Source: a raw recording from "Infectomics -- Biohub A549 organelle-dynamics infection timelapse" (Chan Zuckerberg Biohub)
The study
The archive films live A549 human lung adenocarcinoma cells carrying fluorescent reporters, uninfected or infected with Zika or dengue virus, by combined label-free and light-sheet microscopy. With this marker there are 45 dengue fields (MOI 5, five wells) and 9 uninfected fields (one well).

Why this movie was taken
It is one field of a systematic collection on organelle dynamics during infection, not chosen for what it shows, and may be uneventful. Cells received dengue virus at MOI 5. Left panel, fluorescence: green is G3BP1, a cytosolic protein that gathers in stress granules; magenta is pAL40, a viral infection reporter. From general knowledge, not the record, such flavivirus sensors are anchored in the endoplasmic reticulum and are designed to enter the nucleus when cut by the viral protease. Right panel: label-free phase of the same field, one plane. There are 67 frames, 30 min apart, from 5 to 38 h after infection (archive's hours post perturbation); 0.227 µm per pixel. Fluorescence is a projection that may not span the whole cell depth, shown with gamma 0.7 and fixed contrast; bright parts can saturate. Bleaching, drift and focus are uncorrected. Fields of one well can overlap.

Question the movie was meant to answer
Do the distributions of G3BP1 and the infection reporter, and the cells' appearance, change over time after dengue virus is added, and if so when and in which cells?

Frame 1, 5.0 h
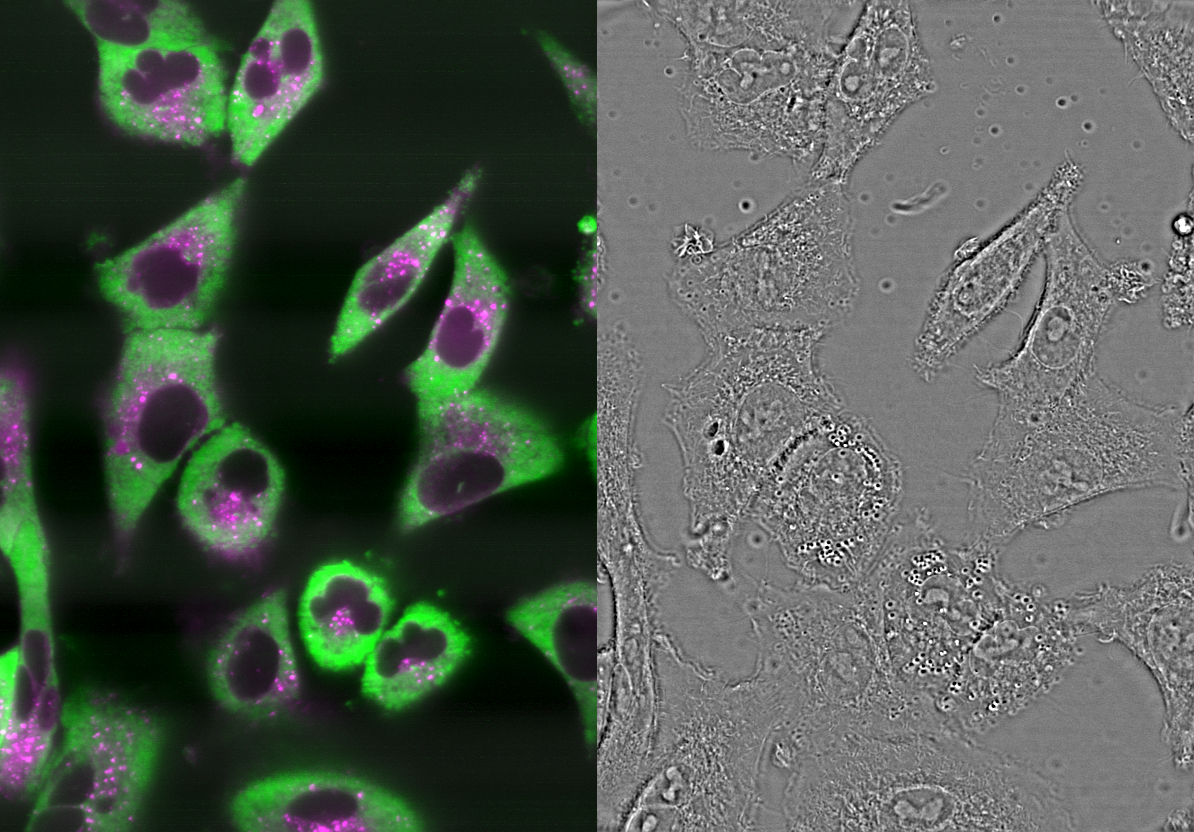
These A549 lung epithelial cells have met dengue virus five hours earlier, and the movie asks when infection takes hold and whether they mount a stress response. In general, dengue enters by endocytosis, and its RNA is translated at the ER into a polyprotein that the viral NS2B-NS3 protease helps cut. If pAL40 works like similar sensors, that protease would release it from the ER and it would fill the nucleus. Double-stranded viral RNA can activate PKR, halting translation and condensing G3BP1 with stalled mRNAs into stress granules, although flaviviruses often suppress this.

At present, neither response is evident. G3BP1 is spread through the cytoplasm and excluded from nuclei, without clear granules, as expected where translation is not broadly arrested. pAL40 remains mostly outside the nuclei, which show at most a faint haze. Its bright juxtanuclear puncta probably lie in Golgi or endolysosomal compartments, or are reporter aggregates, rather than marking viral replication sites.

Most cells are spread and attached, with visible nucleoli. A neighbouring pair has stronger G3BP1 signal, lobed nuclei and many refractile droplets or vacuoles; a nearby rounded cell shares the droplets. These differences may predate infection, so they cannot yet identify infected cells.

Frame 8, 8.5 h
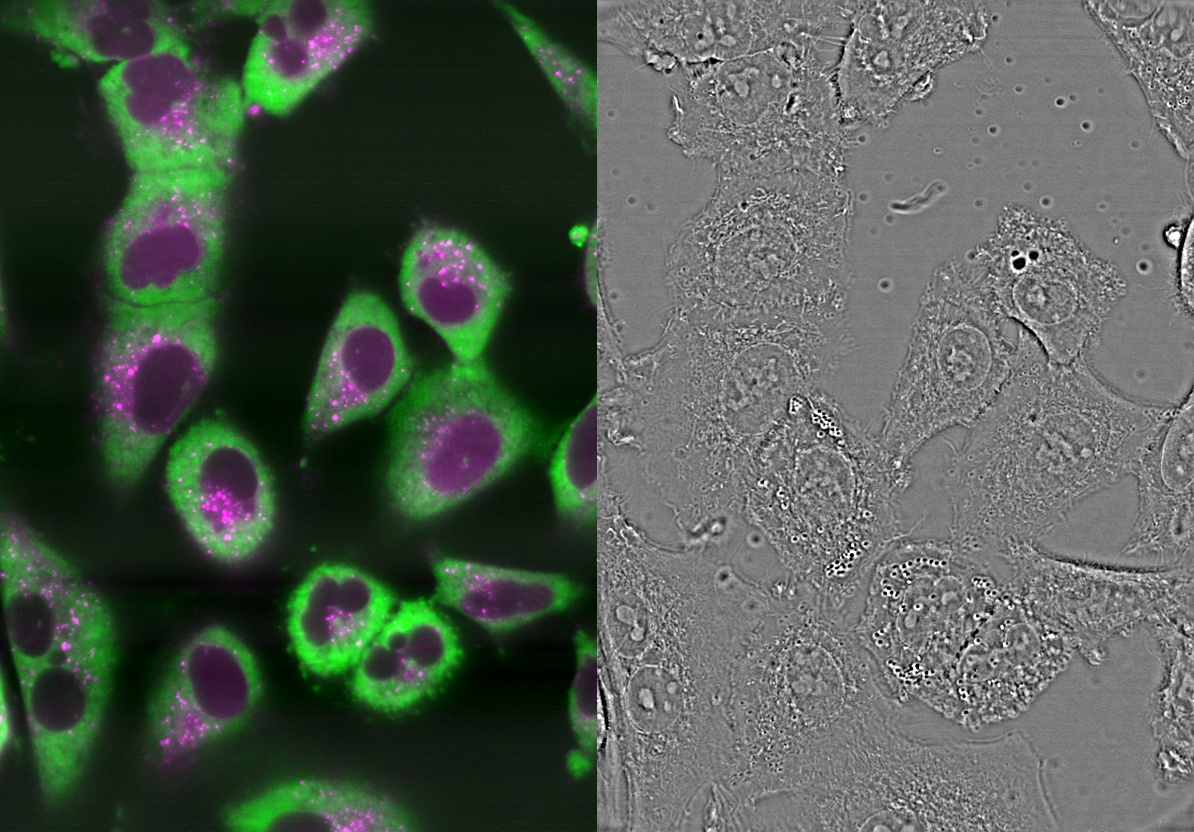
Some cells may be starting to process viral polyprotein. pAL40 haze has risen inside several nuclei, most clearly in the broad cell touching the migrating pair and in cells of the vertical chain. The rise is gradual and uneven: the lobed nuclei of the droplet-rich pair and both nuclei of the binucleate cell stay dark, so a uniform imaging change is unlikely. If the sensor works as assumed, viral protease is releasing small amounts from the ER, but the signal is weak, and out-of-focus cytoplasm or differences in reporter expression could contribute. The juxtanuclear puncta persist.

G3BP1 remains diffuse, so no cell shows stress granules, even those with hazier nuclei. The droplet-rich cells therefore show neither response so far, which suggests their droplets are not a sign of infection.

The cells remain motile: the spindle-shaped cell shortens and broadens. Another, beside the droplet-rich pair, is a rounded ball at 7.0 h and an elongated, attached cell by 7.5 h, probably passing through mitosis, although chromosome separation is not seen.

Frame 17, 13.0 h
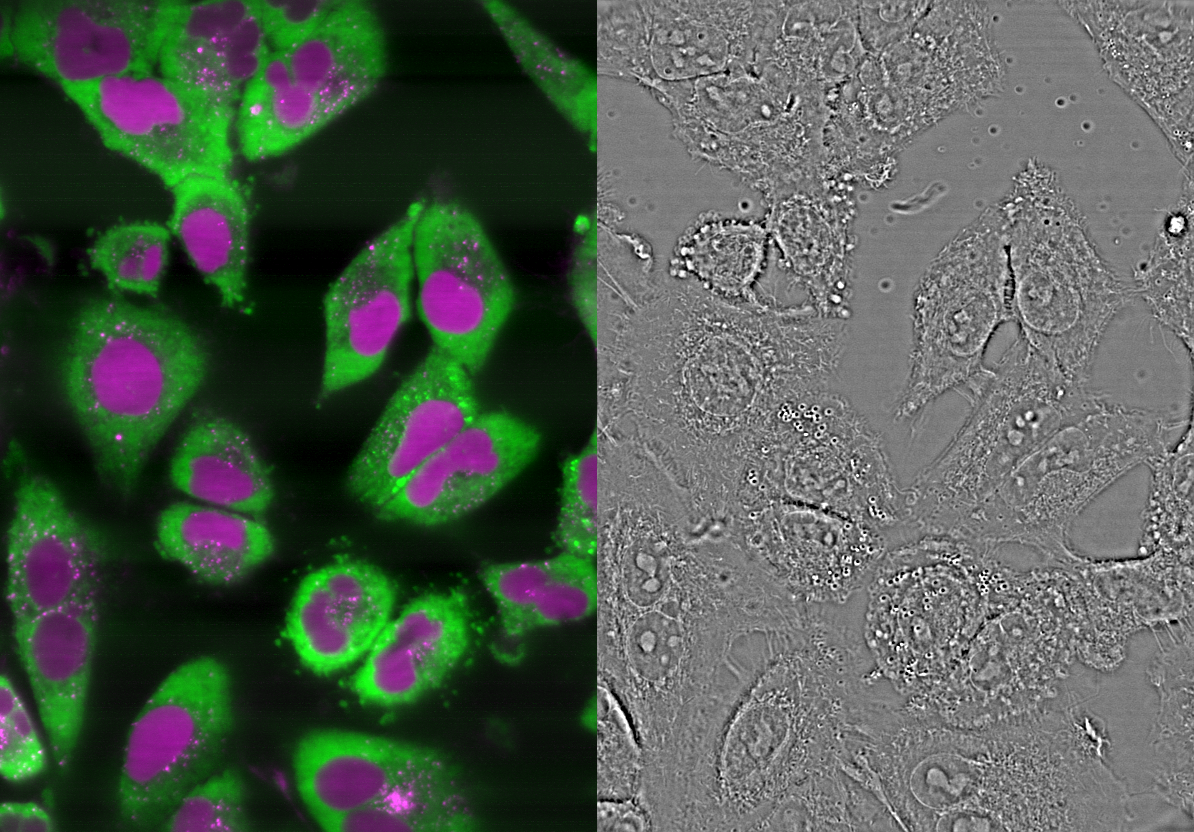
Viral protease activity has probably become widespread. pAL40 fills almost every nucleus by 13.0 h, rising steadily from about 10 h, while its juxtanuclear puncta become fewer or dimmer in many cells. This fits an ER sensor being cut faster than it is replaced, and MOI 5 would infect most cells. In uninfected fields of the same experiment nuclei stay dark, and a similar sensor starts entering nuclei about 8 h after dengue infection but not in mock-infected cells (PMC9640912), so entry without viral protease is unlikely. The droplet-rich pair and the binucleate cell also brighten, though less and later.

The cells still cycle. The broad cell is in metaphase at 9.5 h and is replaced by two daughters by 10.0 h; the single droplet-rich cell rounds up at 12.0 h, with G3BP1 spread throughout as expected after envelope breakdown, and leaves two droplet-bearing daughters. A chain cell rounds and gives an unequal, blebbing pair, probably a division.

G3BP1 stays mostly diffuse, but one daughter of the broad cell and a cell at the field's right margin now have bright cytoplasmic G3BP1 puncta: possible first stress granules, seen only at 13.0 h.

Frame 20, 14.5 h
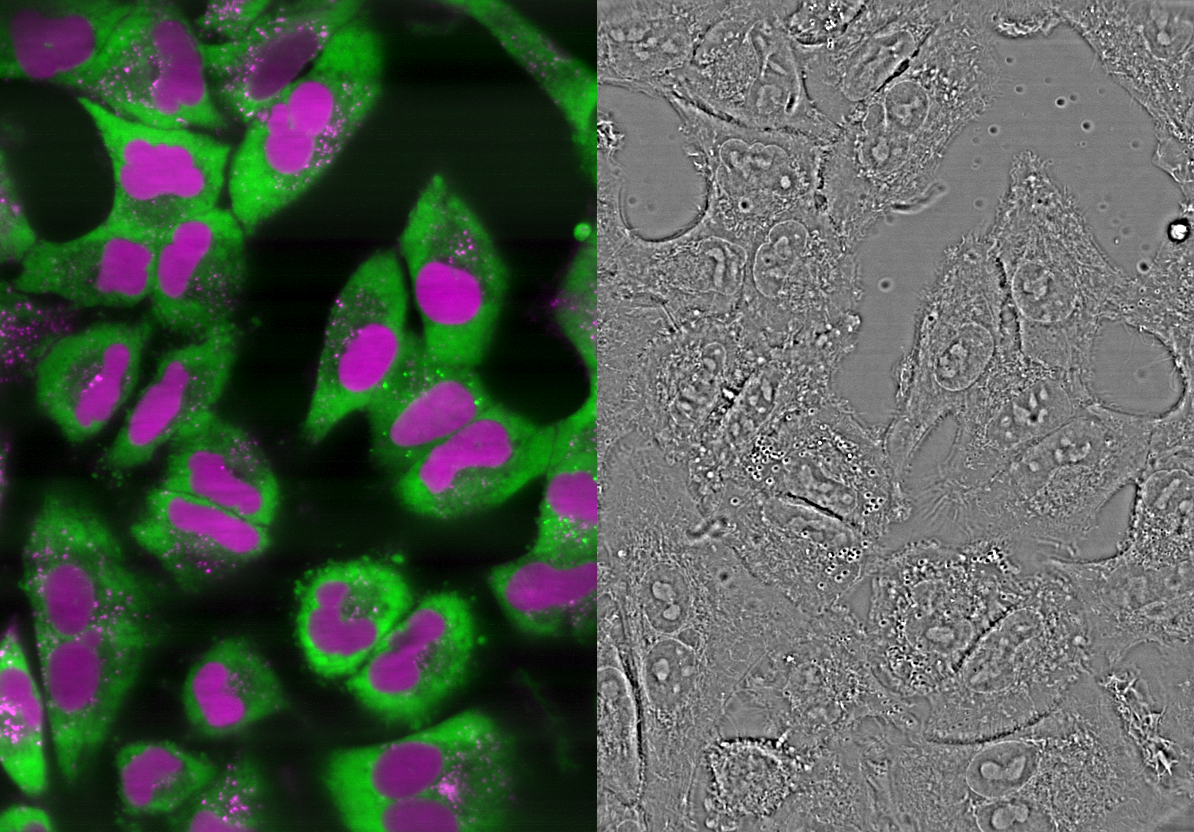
Two more cells divide despite probable viral protease activity, and their divisions show that nuclear pAL40 is a mobile pool. The round-nucleus cell above the droplet-bearing daughters is a ball with retraction fibres at 13.5 h, and the cell below the binucleate one also rounds. Both lose their nuclear pAL40 compartment, with G3BP1 spread throughout, as expected after envelope breakdown. The first yields two daughters by 14.0 h; the second passes through a blebbing pair and has two daughters by 14.5 h. pAL40 refills all four nuclei within about 30–60 min, fitting import of sensor already released from the ER, so refilling need not mean new cleavage.

The unequal chain pair spreads with two pAL40-filled nuclei, supporting division.

G3BP1 puncta persist through 13.5–14.0 h in the broad cell's daughter and in the right-margin cell, then become sparse in both by 14.5 h. They could be short-lived stress granules, but aggregates remain possible. Most cells keep G3BP1 diffuse, so no widespread stress-granule response is evident.

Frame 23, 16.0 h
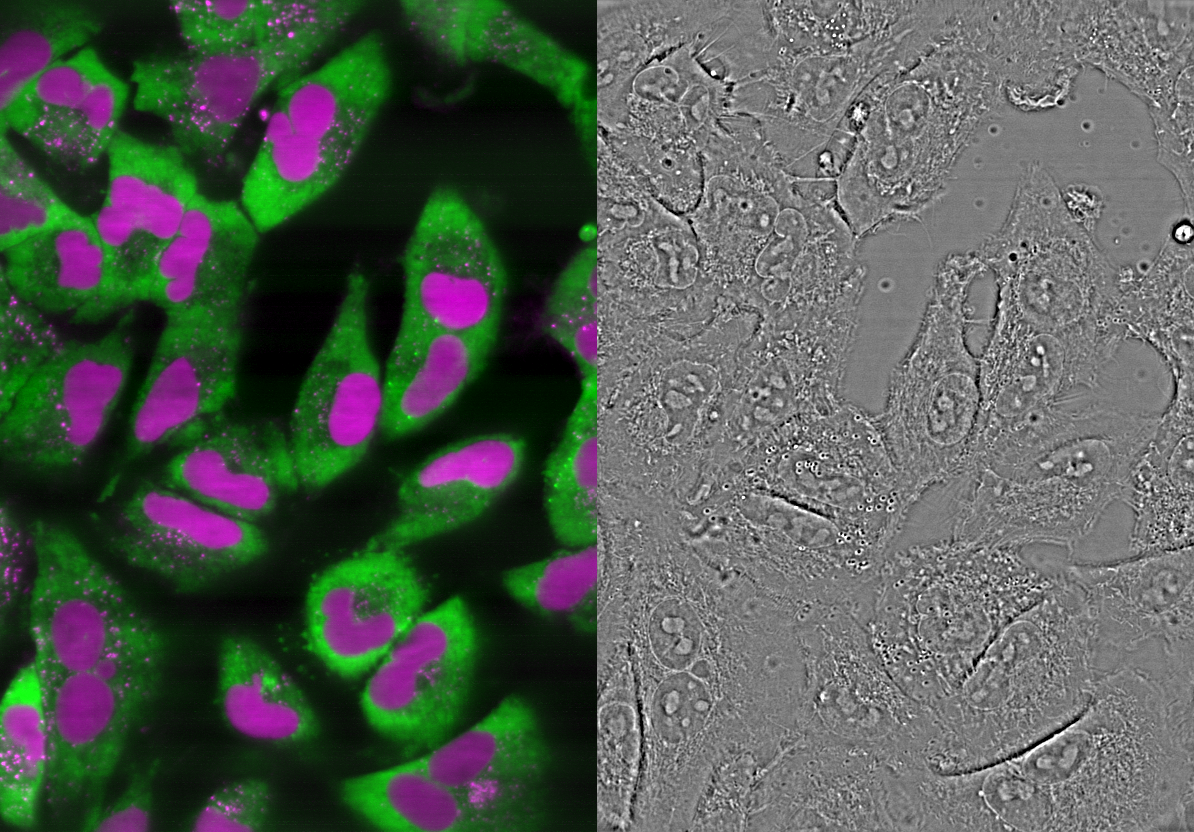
Sensor keeps accumulating in nuclei, more slowly than before, while the cells mainly spread and rearrange. Between 14.5 and 16.0 h nuclear pAL40 rises by about 4% in the spindle cell, 16% in the taller cell and 27% in the late-filling binucleate cell, so cleavage and import probably still outpace loss. Persistent cytoplasmic puncta suggest that some sensor remains trapped or newly made.

The recent daughters flatten as they re-establish adhesion. The broad cell's daughters also separate: one elongates away, while its sister slides beneath the taller cell. That sister keeps a few G3BP1 puncta through 16.0 h. Such sparse, persistent foci weaken the idea of a brief stress-granule episode, and aggregates remain plausible. G3BP1 elsewhere is mostly diffuse, apart from a bright patch near the nucleus of one small daughter from 15.5 h.

In the chain, a lobed nucleus bends into a horseshoe around a G3BP1-poor juxtanuclear zone. In other dengue-infected cells, replication membranes accumulate around the nucleus, so a growing membrane-rich region could be indenting it. Crowding by neighbours, or the centrosome and Golgi, could do the same.

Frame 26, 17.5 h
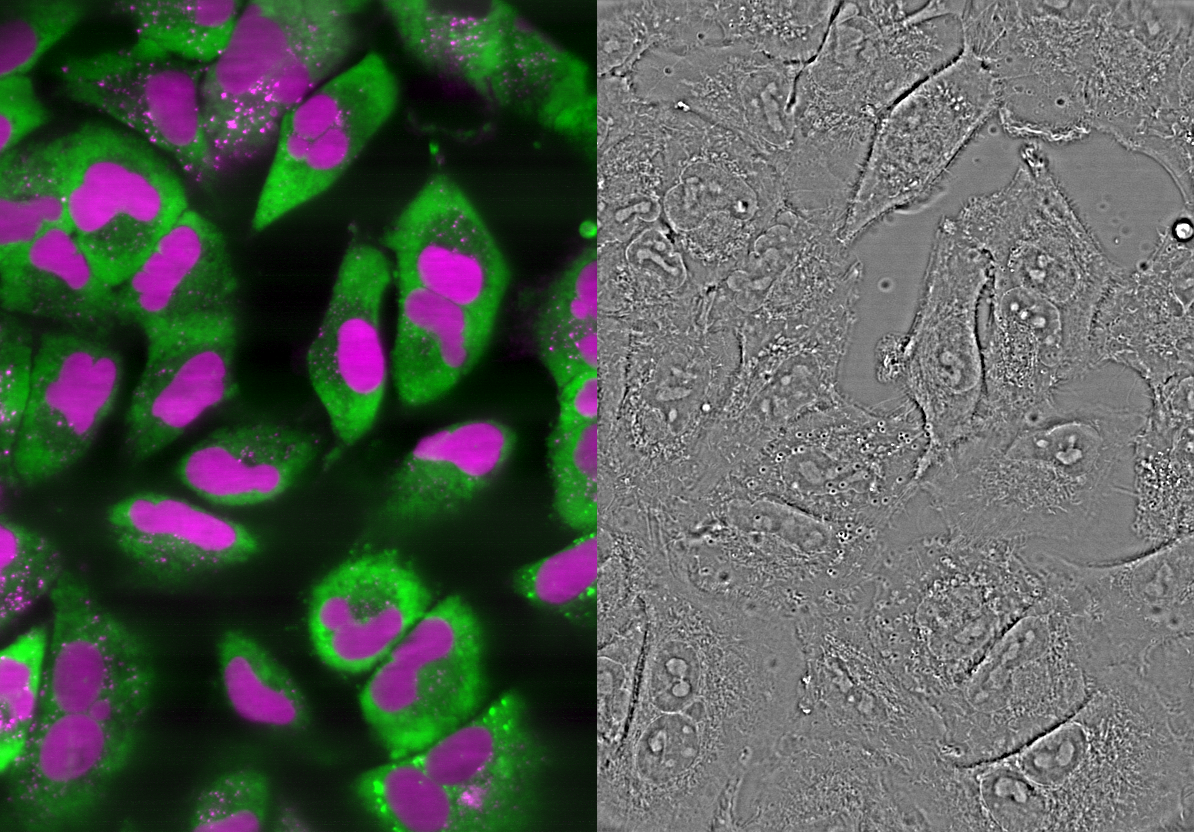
Individual cells now probably begin a true stress-granule response, hours after the pAL40 rise. In the binucleate cell with the juxtanuclear pAL40 cluster, G3BP1 is still diffuse at 17.0 h; by 17.5 h it forms large, bright bodies toward the cell edge while the surrounding cytoplasm dims. That points to existing protein condensing within 30 min, rather than added expression. A cell at the field's right margin shows smaller G3BP1 foci from 17.0 h. Viral double-stranded RNA activating PKR, then eIF2α phosphorylation and stalled translation, is a likely cause, but the movie does not report these steps. Both cells remain attached, so the change is not simply rounding or death.

Most neighbours keep G3BP1 diffuse despite equally pAL40-filled nuclei, so probable protease activity alone does not predict granules; viral suppression or differing RNA exposure could explain this. The small daughter's G3BP1 patch has dispersed. Horseshoe nuclei still curve around G3BP1-poor zones, while the spindle cell retracts its long process.

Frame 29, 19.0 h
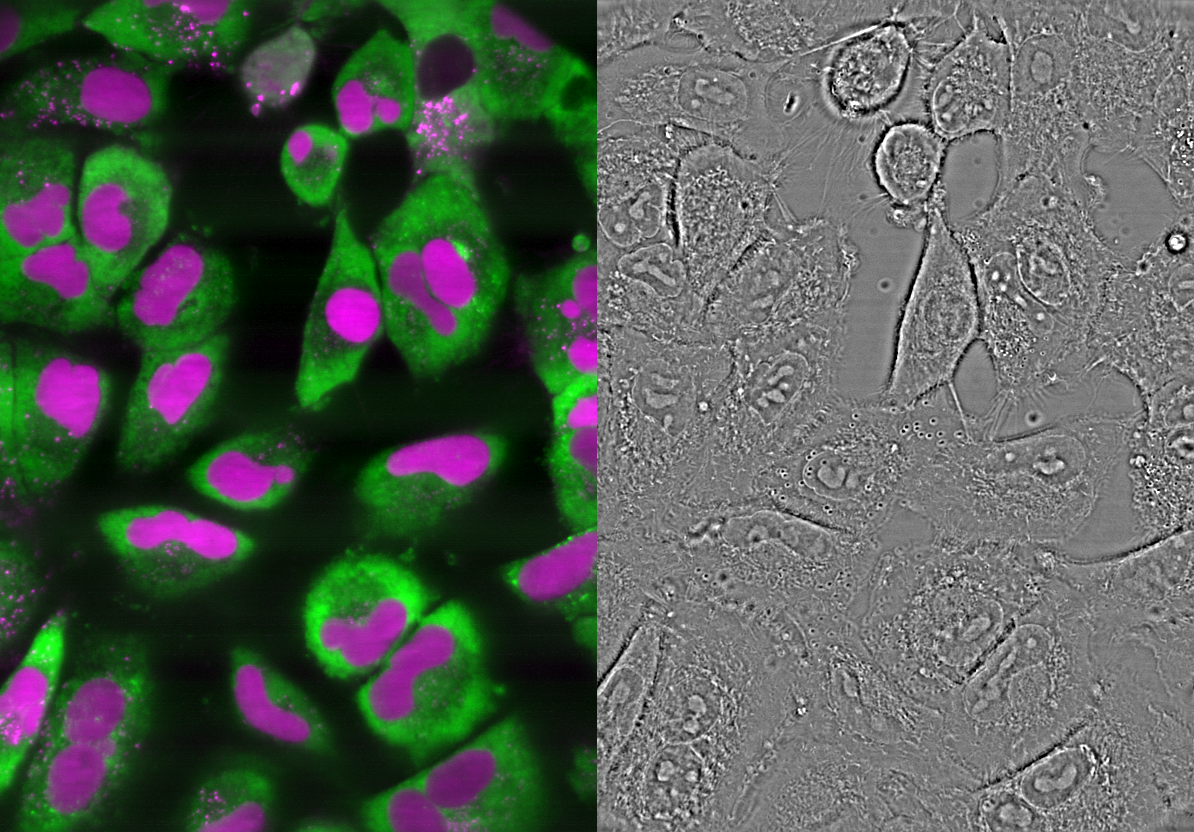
G3BP1 condensation proves reversible, supporting true stress granules over aggregates. The binucleate cell's large bodies shrink by 18.0 h and are nearly gone by 18.5 h. The taller overlapping cell runs a similar course: scattered G3BP1 foci at 18.0 h become fewer and coarser at 18.5 h, probably by fusion, and by 19.0 h mostly one patch beside the nucleus remains. In hepatitis C infection, PKR and GADD34-driven eIF2α dephosphorylation make granules oscillate; something similar may operate here, but neither cell has yet repeated a cycle.

The bilobed-nucleus cell divides, showing a plate-like band at 18.0 h, two balls at 18.5 h and pAL40-refilled nuclei at 19.0 h, all without G3BP1 foci. The puncta-rich neighbour contracts and rounds, mixing its nuclear pAL40 into the cytoplasm, probably entering mitosis.

A cell near the upper daughter now shows a pAL40-poor nucleus amid reporter-rich cytoplasm and puncta. It is probably uninfected or delayed, and argues against simple time-dependent nuclear entry.

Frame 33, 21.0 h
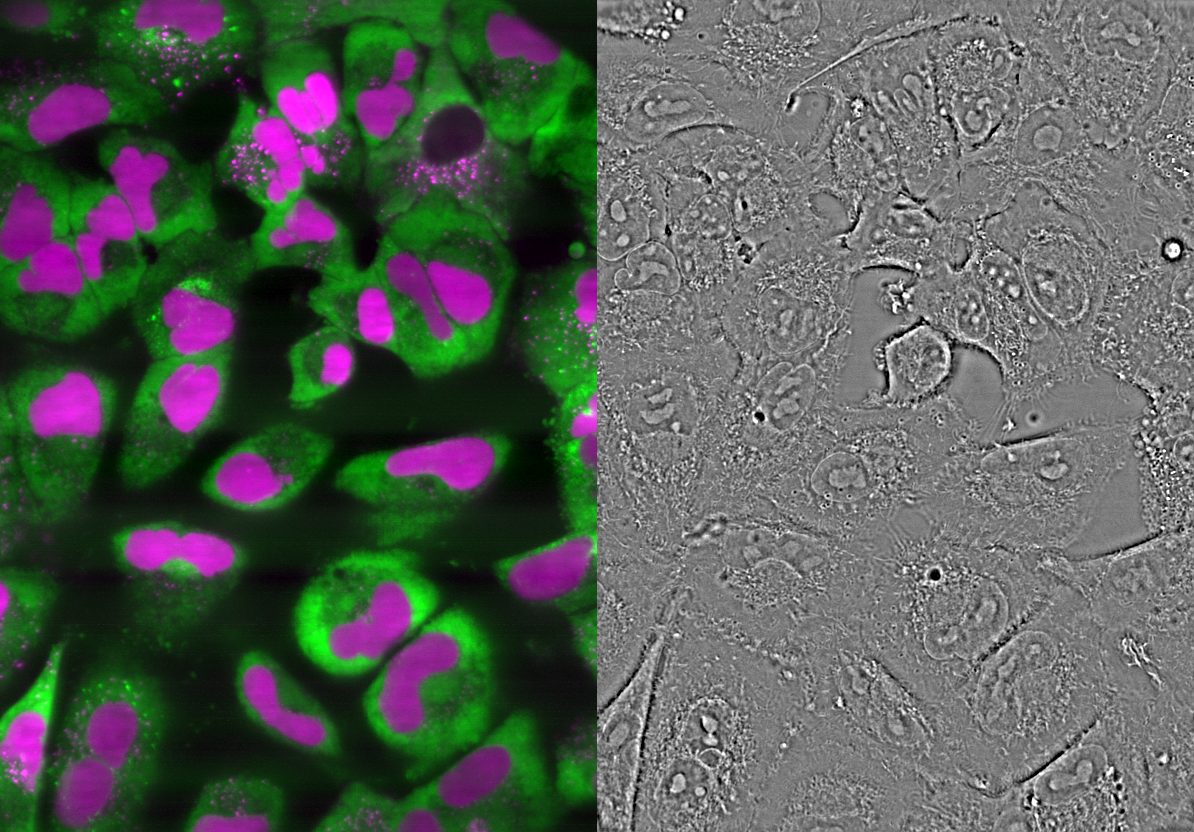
Cell division and stress-granule assembly proceed side by side, in different cells. The horseshoe-nucleus cell in the upper chain rounds by 19.5 h and has two daughters by 20.0 h. The puncta-rich cell is a blebbing pair at 20.0 h, confirming mitosis, and the tapered cell loses its nuclear pAL40 compartment at 19.5 h, furrows at 20.0 h and leaves two daughters by 20.5 h. pAL40 refills the nuclei within about 30 min and none shows obvious G3BP1 granules. Several daughters soon have lobed nuclei, so uneven nuclear reassembly could explain such shapes without viral membranes.

In the cell just below the upper chain, scattered G3BP1 foci form by 19.5 h, then gather into a juxtanuclear patch by 20.5–21.0 h. The lower droplet-bearing daughter does the same faster: its G3BP1 is diffuse at 19.5 h, forms foci beside the nucleus at 20.0 h, and lies only in the nuclear hollow by 20.5 h, softening by 21.0 h. Both repeat the taller cell's course, which probably reflects granule fusion and microtubule-based transport toward the centrosome. The right-margin cell's foci swell at 20.0 h, then diminish, again showing reversibility. The pAL40-poor nucleus stays dark.

